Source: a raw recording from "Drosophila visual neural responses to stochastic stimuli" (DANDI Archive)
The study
The authors image neurons of the motion-detection circuit in the optic lobe of living flies during visual stimulation. They alter ion channel expression in single cell types to ask how input timing sets the speed tuning of direction-selective T4 (light-edge) and T5 (dark-edge) cells.

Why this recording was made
It is one of many, not chosen for what it shows, and may be uneventful. By its label (T4T5_GC6f_TNT) it is a genetic control: a female with the tetanus toxin transgene but no target cell type. T4 and T5 carry GCaMP6f, brighter as calcium rises. Two-photon imaging, 930 nm excitation. Left: fluorescence, fixed contrast. Right: dF/F against each pixel's 25th percentile in this clip, black -50.5% to white +313.2%. 195 frames, 0 to 59.69 s, about 0.31 s apart, each averaging 4 raw frames (1-780 of 12762; 13 Hz assumed, though a header says 3 Hz). Fast changes are blurred. Scale and the stimulus during this clip are not recorded; orientation may be rotated or mirrored. Frames appear already motion-corrected; 32 raw frames were moved back, so jumps, black margins and edge artefacts are possible. Horizontal stripes or uniform flicker are probably stray stimulus light. No bleaching correction; 1 px smoothing.

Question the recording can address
Does T4/T5 calcium signal change during this minute, where and when, and can any change be told from noise, movement or stray light?

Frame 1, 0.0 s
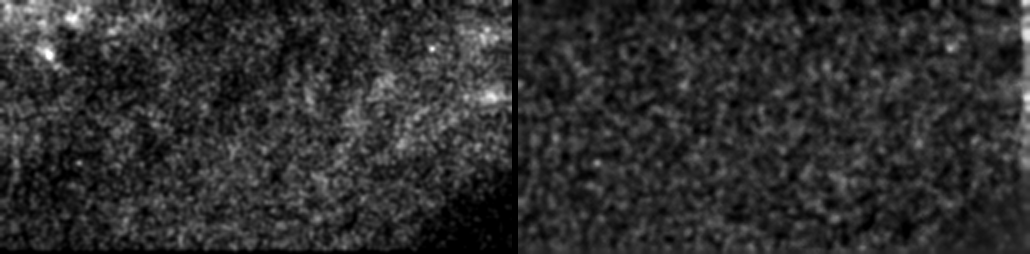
T4 and T5 neurons compute the direction of visual motion in the fly's optic lobe. From other work, T4 dendrites in the medulla compare light-edge inputs arriving with different delays from neighbouring points in the visual field, and T5 dendrites in the lobula do the same for dark edges. Both send axons to the lobula plate, where four layers each receive one preferred direction. Depolarisation opens voltage-gated calcium channels, so GCaMP6f brightens when a cell is driven, with kinetics that, like the frame averaging, blur fast responses. Without a driver for the toxin in a target cell type, this control should have intact inputs, giving the reference for how input timing sets speed tuning.

The arbors look near their resting calcium level now. GCaMP6f fills a dim, diffuse, faintly streaked region, probably neuropil of interwoven terminals or dendrites, which cannot be assigned to a layer here. One corner lacks labelled tissue. A few bright patches near two edges may be denser processes, cell bodies or higher resting calcium; they barely stand out in dF/F, so they are not clearly active. The remaining dF/F speckle, including the close-up, looks like photon noise, and the bright strip along one border is probably a motion-correction artefact.

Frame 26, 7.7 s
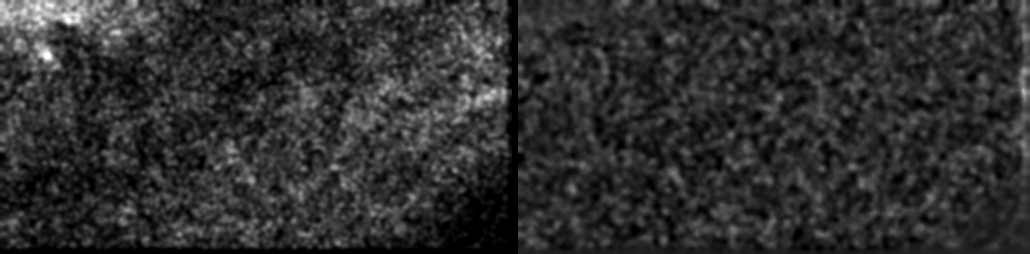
The T4 and T5 arbors show no resolvable calcium response over these eight seconds. A driven group of neighbouring columns, or a whole lobula plate layer, should brighten together and then fade over several frames as GCaMP6f releases calcium. Instead, dF/F stays as speckle that rearranges from one moment to the next, with no patch that persists or spreads. The bright corner patches and the oblique, process-like streak near the opposite edge stay in place. The corner looks somewhat fuller and the streak varies in sharpness, but neither gives a matching dF/F rise, so slight movement of tissue through the focal plane is more likely than activity.

The border strip fades, vanishes and partly returns as the black margin beside it changes width, which strengthens the motion-correction reading. The cells may be unstimulated, or responding too weakly, briefly or sparsely to exceed the noise; without the stimulus record, this quiet says nothing about their tuning.

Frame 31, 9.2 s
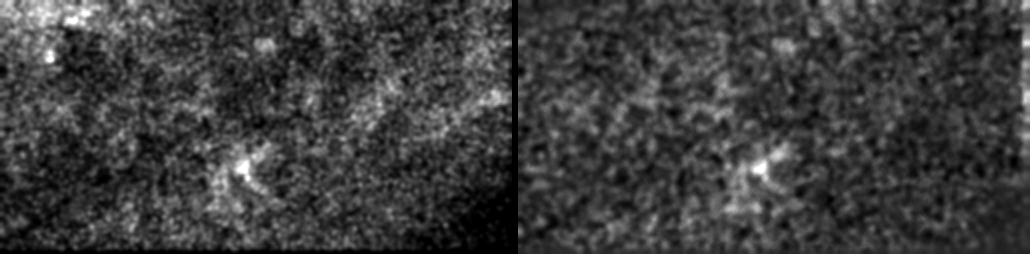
A response begins to travel through the T4 or T5 arbors here, the first of the clip. GCaMP6f first rises as haze at the tissue edge below the bright patches at 8.6 s, the haze moves inward by 8.9 s, and at 9.2 s a compact node with short branches stands out near the middle of the neuropil while the edge has already dimmed. A weaker, separate patch appears beside it. Such an order could mean a stimulus edge crossing neighbouring retinotopic columns, but that is a guess without the stimulus record.

A diffuse rise accompanies the front: the neuropil background gains about a fifth between 8.6 and 9.2 s, while the unlabelled corner hardly changes yet. Stray light should lift both, so this early haze probably comes from labelled processes, partly out of focus.

The branching shape argues against photon noise or striped stray light. Sideways movement explains little, because the tissue is displaced by less than 1% of the field width while the signal crosses nearly half of it. A shift in depth is not excluded, but would have to reveal arbors in sequence.

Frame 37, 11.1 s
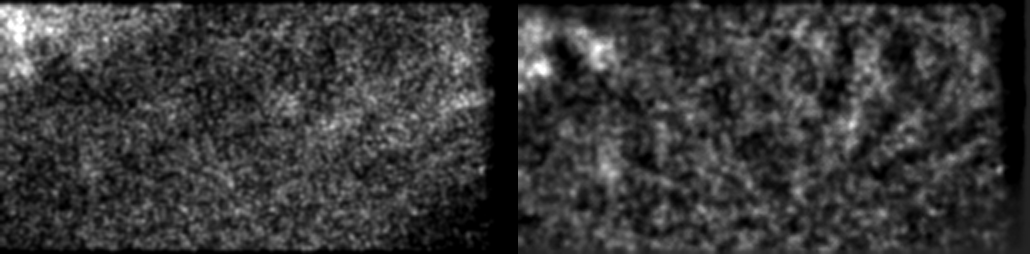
The T4/T5 response passes on along the neuropil and reaches its far side about 1 s after it began. As the central node falls to about half at 9.5 s and a quarter at 9.8 s, processes along the oblique streak and at the tissue border brighten at 9.5 s; the streak is fading at 9.8 s, when the border is still bright, and little is left by 10.5 s. The node's fall over successive steps in one place is what GCaMP6f releasing calcium should give. The tissue moves by less than 1% of the field width meanwhile, so a stimulus edge recruiting retinotopic columns in order fits better than displacement.

From 9.5 s the unlabelled corner also brightens. That is light without T4/T5 processes to produce it, so stray stimulus light is probably increasing; the screen may be getting brighter as these cells respond.

The change at 11.1 s is movement: the whole tissue is displaced by about 5% of the field width, the margin widens, and the corner's strong dF/F has dark areas beside bright ones, as displaced bright tissue would produce. It is no evidence that those cells responded.

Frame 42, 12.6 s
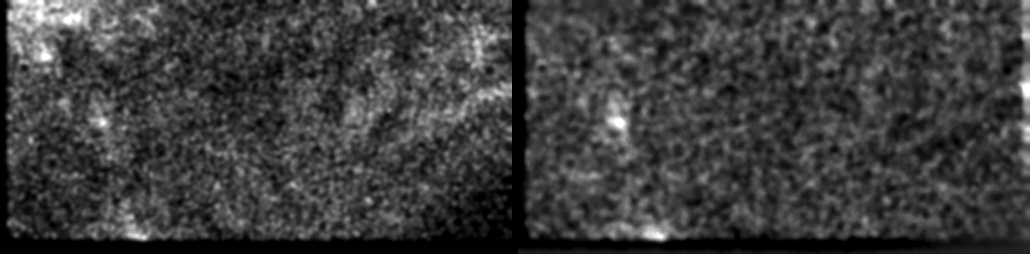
A small group of T4 or T5 processes probably raises its calcium at 12.6 s. GCaMP6f brightens a compact spot with a faint tail in the neuropil near the bright corner, in both fluorescence and dF/F, within one 0.31 s step. The corner and the oblique streak now look bright in fluorescence but neutral in dF/F, so the tissue is near its usual position, and sideways displacement explains this spot poorly. A shift in depth could still have brought a bright process into focus. The second bright patch, on the tissue border, is less reliable because the margin there is moving.

The preceding second was mostly movement: the corner's paired bright and dark areas persisted to 12.0 s, then weakened and vanished as the tissue returned, supporting the earlier reading. A brief node near the streak at 11.4 s fell within that displacement and cannot be credited to calcium. Whether the new spot fades over several frames with steady landmarks will be the better test.

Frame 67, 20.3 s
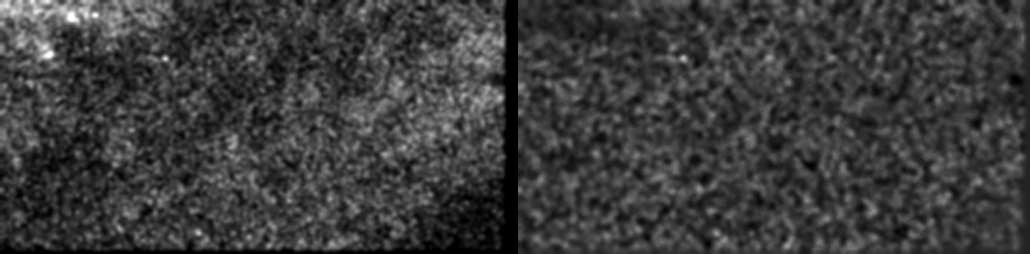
The T4 and T5 arbors lose their local response, but the whole field stays brighter than before it, probably from stimulus light rather than calcium. The spot near the bright corner falls to about 60% at 12.9 s and is back near the noise at 13.2 s, while the patch at the tissue border stays bright at 12.9 s and falls at 13.2 s. This decline at fixed places, with the corner landmark steady, suits GCaMP6f releasing calcium after a brief drive and makes both candidates a little stronger, though the border patch lies beside a moving margin.

From about 13.5 s the neuropil background is about a quarter above its level before 8.6 s. The unlabelled corner gains the same absolute amount, roughly doubling, and dim and bright tissue gain equally. A shared calcium rise would scale with labelled tissue, so stray light is the likelier cause, and the screen was probably brighter from 13 to 20 s.

The pinpoints at 13.8, 16.6 and 20.3 s each appear elsewhere and none persists, so they are probably photon or detector noise. No later group rises above the dF/F speckle: T4 and T5 stay locally quiet under this apparently steady light.

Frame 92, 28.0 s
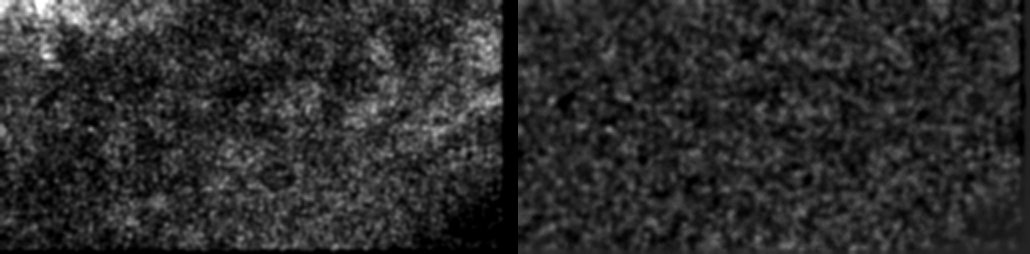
The T4 and T5 arbors stay mostly quiet from 20.3 to 28.0 s while the light reaching the detector falls. Between about 21.5 and 25.5 s the whole field dims by the amount it had gained from 9 to 13 s. The unlabelled corner loses as much as the neuropil, so fading stimulus light explains this better than bleaching, focal drift or a fall in resting calcium.

During that dimming a small group at the neuropil border on the side of the bright patches gives a weak candidate response: one spot at 24.6 s and a second, further along, at 24.9 to 25.2 s, each several times the local noise. The tissue is nearly still, but each spot lasts only one or two steps, so confidence is low. If the dimming is a dark edge crossing the screen, T5 cells would be the ones to respond, but that is a guess.

The oblique processes look sharper at several moments and softer at 25.5 s, without a matching dF/F rise along them, so small changes in focus explain this better than calcium. The other bright grains in the neuropil change place each time, as photon noise would.

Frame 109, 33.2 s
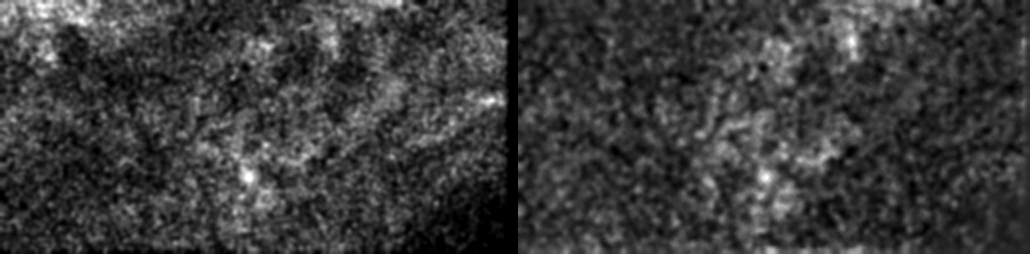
A broad group of T4 or T5 processes raises its calcium together by 33.2 s, the strongest response so far. The arbors are still quiet at 32.9 s; within one 0.31 s step GCaMP6f brightens along an irregular band across the middle of the neuropil, with a compact node, branching patches and a short bright process toward the opposite edge. The same structures stand out in fluorescence.

The bright corner patches stay in place and neutral in dF/F, and the tissue is displaced by less than 1% of the field width, so sideways movement does not explain the band. Its patchy, branching shape does not fit striped or uniform stray light. A diffuse rise spreads through the labelled neuropil at the same moment, while the unlabelled corner has not yet brightened, as in the first response at 9 s. Out-of-focus active processes could produce that haze.

Joint brightening of many neighbouring arbors is what a moving edge, or drive to one directional layer, could produce, but without the stimulus record or anatomical orientation this is a guess. The order of recruitment is not resolved.

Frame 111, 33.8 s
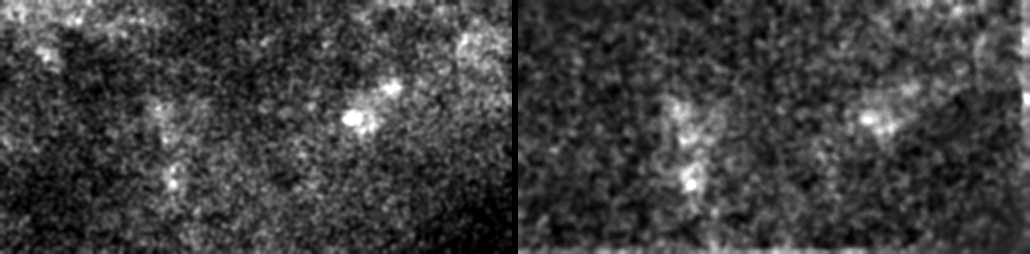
T4 or T5 processes raise their calcium in sequence, and the response leaves the central band in two directions. At 33.5 s the band's node has fallen to about half, and by 33.8 s to the noise. From 33.5 s processes at the near end of the oblique streak brighten; by 33.8 s that signal has moved along the streak toward the tissue border. On the other side of the band, a haze at 33.5 s becomes a separate, sharply bright branched group at 33.8 s.

The node's fall in place over two steps suits GCaMP6f after a brief rise, and the corner landmark is not displaced at 33.8 s. A bright process near the border disappears while a rounded outline appears beside it, so focus may still have shifted locally.

Two fronts moving apart would be odd for one map of visual space swept once. They could arise if the plane cuts two sets of processes, such as different layers or neuropils, whose retinotopic maps run differently, or if the stimulus moves outward. The anatomy here cannot decide.

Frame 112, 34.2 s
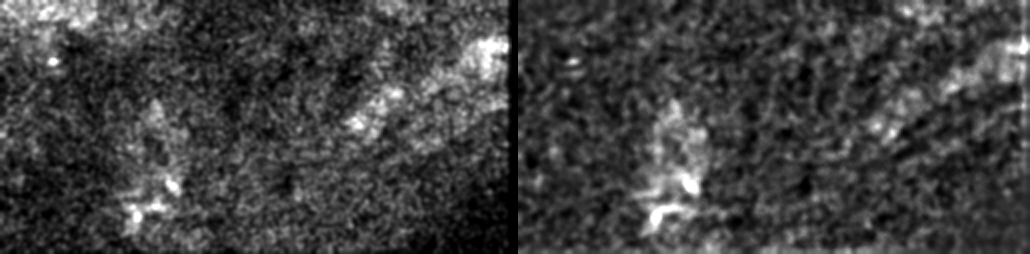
Both T4 or T5 fronts advance. In the group that brightened at 33.8 s, the brightest node stays almost in place and reaches its peak, while a curved process ending in a swelling, with a thinner branch beside it, brightens just beyond within one 0.31 s step, in both fluorescence and dF/F. Calcium spreading into connected branches, or neighbouring cells driven slightly later, could produce this; the frames cannot separate them.

Along the oblique processes the inner node falls to about half as the outer stretch rises and the signal reaches the tissue border. This is a real advance, not displacement: the tissue has shifted by only about 1% of the field width, whereas the signal has moved along the streak by about ten times that. The shift does explain the dark band beside the streak in dF/F and the slight move of the corner landmark.

A change in depth may still have helped reveal the new branches, but the node's persistence in place favours a calcium response there.

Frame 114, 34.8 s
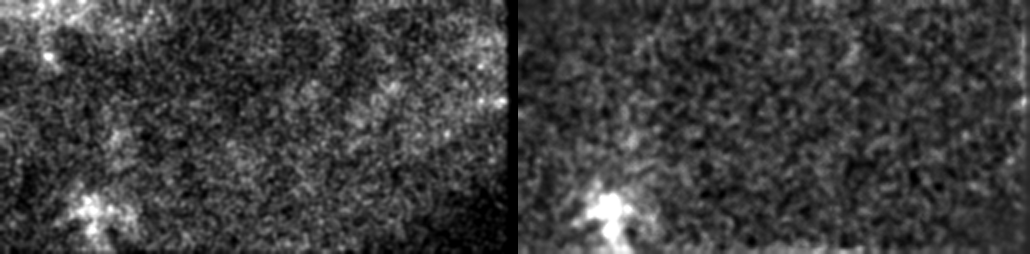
T4 or T5 calcium signal probably passes on to a neighbouring group, whose arbor now gives one of the strongest dF/F rises so far. The node from 33.8 s is lost by 34.5 s, while the swelling of the curved process stays bright almost in place amid new patchy haze beside it. One step later, GCaMP6f lights a broad branched arbor with a stalk, further along the same direction, and the haze above fades to a weak remnant. This local succession fits a stimulus crossing adjacent retinotopic columns better than calcium spreading through one cell, because the earlier parts dim as the next brighten.

The corner landmark moves only slightly, far less than the signal, so sideways displacement cannot explain the handover. A bright arbor slanting through a drifting focal plane could still mimic it. The oblique processes soften and return to neutral dF/F, through fading calcium or the same shift in focus.

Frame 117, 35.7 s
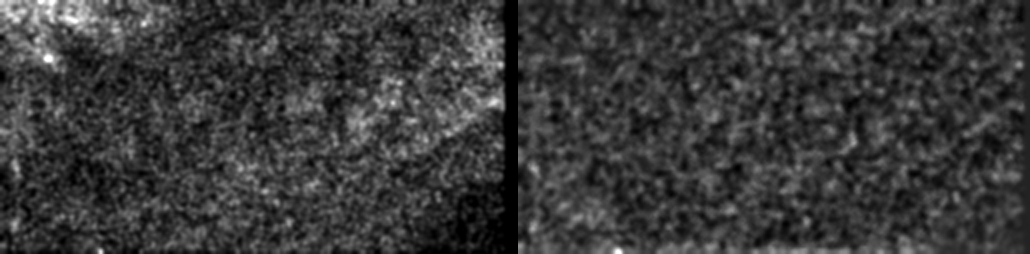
The T4/T5 response completes its passage to the neuropil edge, and the arbor that brightened at 34.8 s shows the clearest decline so far. Measured at one place, its signal falls to about 55% at 35.1 s, 20% at 35.4 s and near nothing at 35.7 s. Halving in about one 0.31 s step suits GCaMP6f releasing calcium after a brief drive ends. The nodes and dimmer loop at 35.1 s include processes nearer the tissue edge that peak only then, one step after the arbor, so the front moves on once more before it leaves the field or dies out.

The tissue holds its place to within about 1% of the field width throughout, although the corner landmark looks softer at 35.4 s. It is sharp again at 35.7 s, yet the arbor does not return. This favours falling calcium over a temporary loss of focus. The small spots near the tissue borders at 35.7 s are too brief and too close to the edge to count as a further relay.

The unlabelled corner has brightened since about 33.5 s, as it did after 9.5 s, so stimulus light is probably increasing again.

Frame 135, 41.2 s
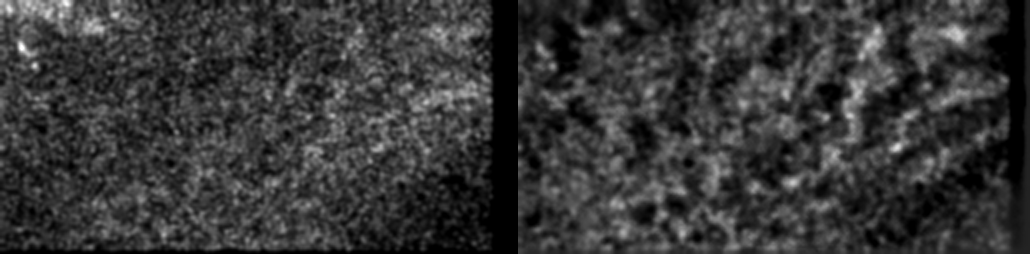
A small group of T4 or T5 processes at the tissue border, beyond the oblique streak, probably raises its calcium around 36.6 s. GCaMP6f rises faintly there from 36.0 s, peaks at 36.6 s and falls to about half by 36.9 s, leaving a weak tail until about 38.5 s. The tissue shifts by less than 1% of the field width, but the site adjoins the margin and a bright resting process, so this candidate is weaker than the travelling responses. The other arbors stay quiet through 40.3 s.

The whole field remains about a quarter brighter than before 33 s, and the unlabelled corner gains as much as the neuropil, so this plateau is probably stimulus light rather than sustained calcium.

The widespread change at 41.2 s is brain movement, not a shared response. The tissue blurs at 40.9 s and is displaced by about 4% of the field width at 41.2 s, the margin widens, and dF/F breaks into neighbouring bright and dark patches and streaks, as misplaced structure would produce. Without any matching brightening in fluorescence, these branch-like dF/F shapes cannot be credited to calcium, though a response hidden by the movement cannot be excluded.

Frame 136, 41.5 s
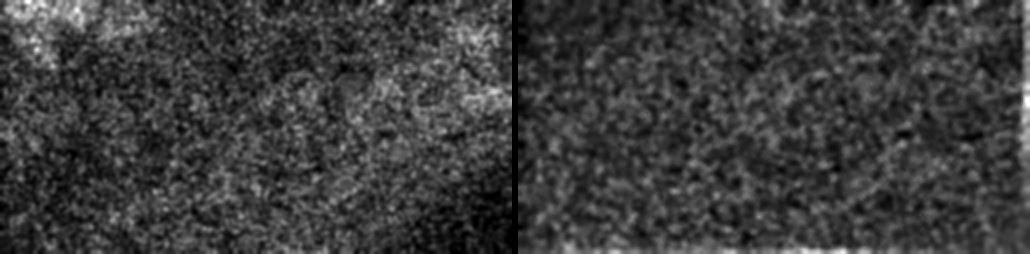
The T4 and T5 arbors are back near resting calcium at 41.5 s, and the way they got there supports brain movement as the cause of the pattern at 41.2 s. The branch-like bright patches along and above the oblique processes vanish from dF/F within one 0.31 s step, and the dark patches beside them recover at the same time. Falling calcium could dim the bright branches, but would not also refill their dark neighbours; tissue sliding back into register does both.

The landmarks agree: the margin closes, the corner patches look full again, and the processes near the opposite edge are bright in fluorescence yet neutral in dF/F, as resting structure in its usual place should be. The corner's small bright spot is less distinct, so depth may still differ slightly. The bright border strips follow the closing margin and do not report calcium. No group of arbors stands above the speckle, so any brief response during the movement left no resolvable trace.

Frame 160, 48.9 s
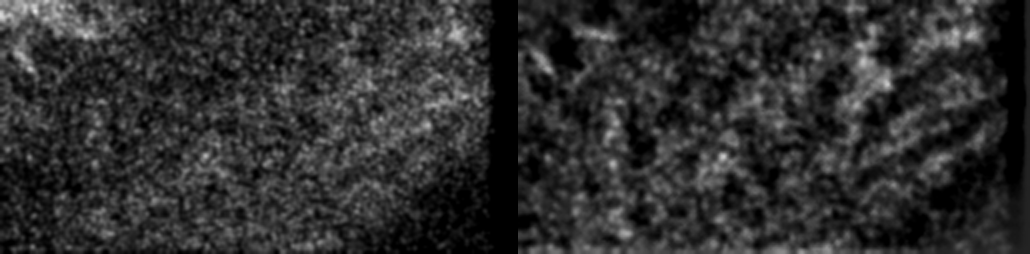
A weak response probably travels through the T4 or T5 arbors between 46.2 and 48.0 s, as stimulus light fades. A patch brightens near the middle of the neuropil at 46.2 s; by 46.5 to 46.8 s it is gone and a pair of patches nearer the edge has risen, falling to about half at 47.1 s; a spot at the tissue edge brightens at 48.0 s. Each stands roughly ten times above its local noise, in both fluorescence and dF/F, with the tissue displaced by less than 1% of the field width. The order repeats the route of the front from 33.8 to 35.4 s, at lower strength. The last spot is separated by a gap, so its link to the others is less sure.

Over roughly 45 to 50 s the neuropil and the unlabelled corner dim together, so the light on the screen is probably falling. T5 cells answering a dark edge would fit, but this is a guess.

At 48.6 to 48.9 s brain movement takes over: the tissue is displaced by about 5% of the field width, the corner landmark is drawn into a streak, and dF/F breaks into bright and dark bands along the oblique processes without matching fluorescence. Its cause, perhaps a body or proboscis movement, is not visible, and responses hidden beneath it cannot be excluded.

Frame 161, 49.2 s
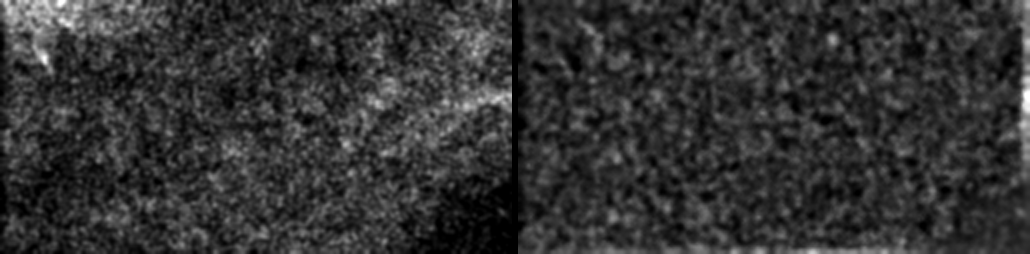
The T4 and T5 arbors are back near resting calcium at 49.2 s, which supports brain movement as the source of the banding at 48.9 s. Along the oblique processes, the bright bands and the dark gaps between them both become neutral in dF/F within one 0.31 s step. Calcium leaving active processes would not refill the gaps, and the arbor that brightened at 34.8 s still showed separate nodes one step later, whereas here no branched remnant is left.

The tissue has returned to its usual place: the corner landmark is compact again, and the oblique processes are sharp in fluorescence without a dF/F rise, as resting structure should be. A faint streak near the corner suggests slight residual displacement, and the bright border strip follows the closing margin. One isolated dF/F spot in the neuropil is too small and brief to separate from noise. The displacement therefore lasted well under a second and left no detectable response behind.

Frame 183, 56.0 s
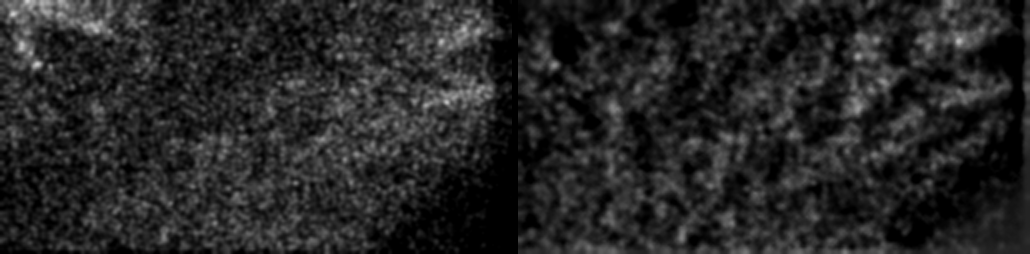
The T4 and T5 arbors stay near resting calcium through 54.8 s, then brain movement probably disturbs them at 56.0 s. In the moments sampled, faint patches and curved outlines in the neuropil, such as those at 51.4 and 53.8 s, do not persist or rise above the dF/F speckle. The oblique processes stay near neutral, so no response is supported, although a brief one could fall between samples.

At 56.0 s, bright and dark bands alternate along the oblique processes, and a dark patch opens in dF/F where bright corner tissue had been. Fluorescence does not brighten to match, the corner patches are displaced and the margin widens. Active processes would not darken their neighbours; misplaced resting structure would.

The last three disturbances fall about 7 to 8 s apart, perhaps from a repeated body movement, but three events cannot establish a rhythm. The bands should vanish together if the tissue returns.

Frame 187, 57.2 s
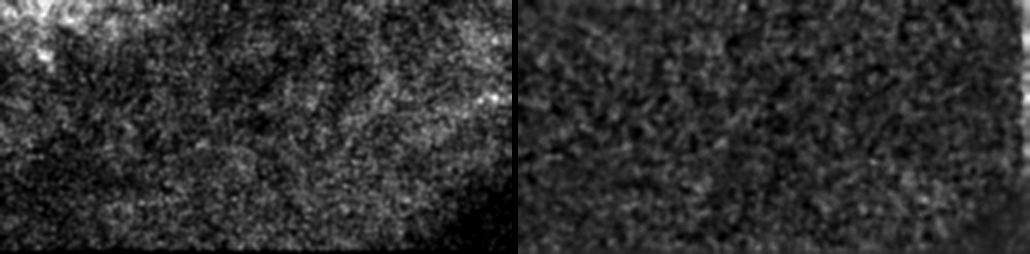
The T4 and T5 arbors are back near resting calcium by 56.3 s and stay there through 57.2 s, so the disturbance at 56.0 s was very probably brain movement. The bright bands along the oblique processes and the dark gaps between them became neutral in dF/F together, within one 0.31 s step, as predicted for tissue sliding back into register. The dark patch near the corner refilled at the same time, which falling calcium in active cells cannot explain.

The corner landmark is soft at 56.3 s and compact from 56.6 s, so focus may have settled slightly later than sideways position. The oblique processes then look sharp in fluorescence but stay neutral in dF/F, as resting structure should. Their bright ends at the border lie where the moving margin distorts the baseline, so they do not report calcium. A faint dF/F patch near the unlabelled corner at 57.2 s barely exceeds the speckle and is not a supported response.

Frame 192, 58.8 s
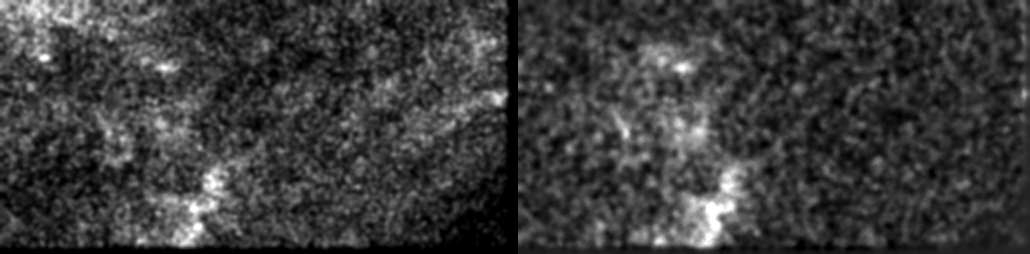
T4 or T5 arbors respond strongly again at 58.8 s, after a build-up that moves in from the tissue edge. Haze gathers at the edge below the bright patches at 58.2 s and reaches the adjoining neuropil and its other border by 58.5 s. Within the next 0.31 s step, GCaMP6f lights a thick branched arbor running inward from that border, with weaker patches and a short process between it and the bright corner. All stand out in both fluorescence and dF/F.

The corner landmark and oblique processes stay neutral in dF/F and move by only about 1% of the field width, without the paired dark bands of the movement episodes, so sideways displacement explains this poorly. A shift in depth remains possible.

The start repeats that at 8.6 s: the same edge first, then inward. The three strong responses begin at about 8.6, 33.2 and 58.2 s, roughly 25 s apart, and the unlabelled corner, which contains no T4/T5 processes, began to brighten within about 1 s of each earlier onset. A stimulus that repeats or changes about every 25 s is therefore a better explanation than spontaneous activity, though what it showed is unknown.

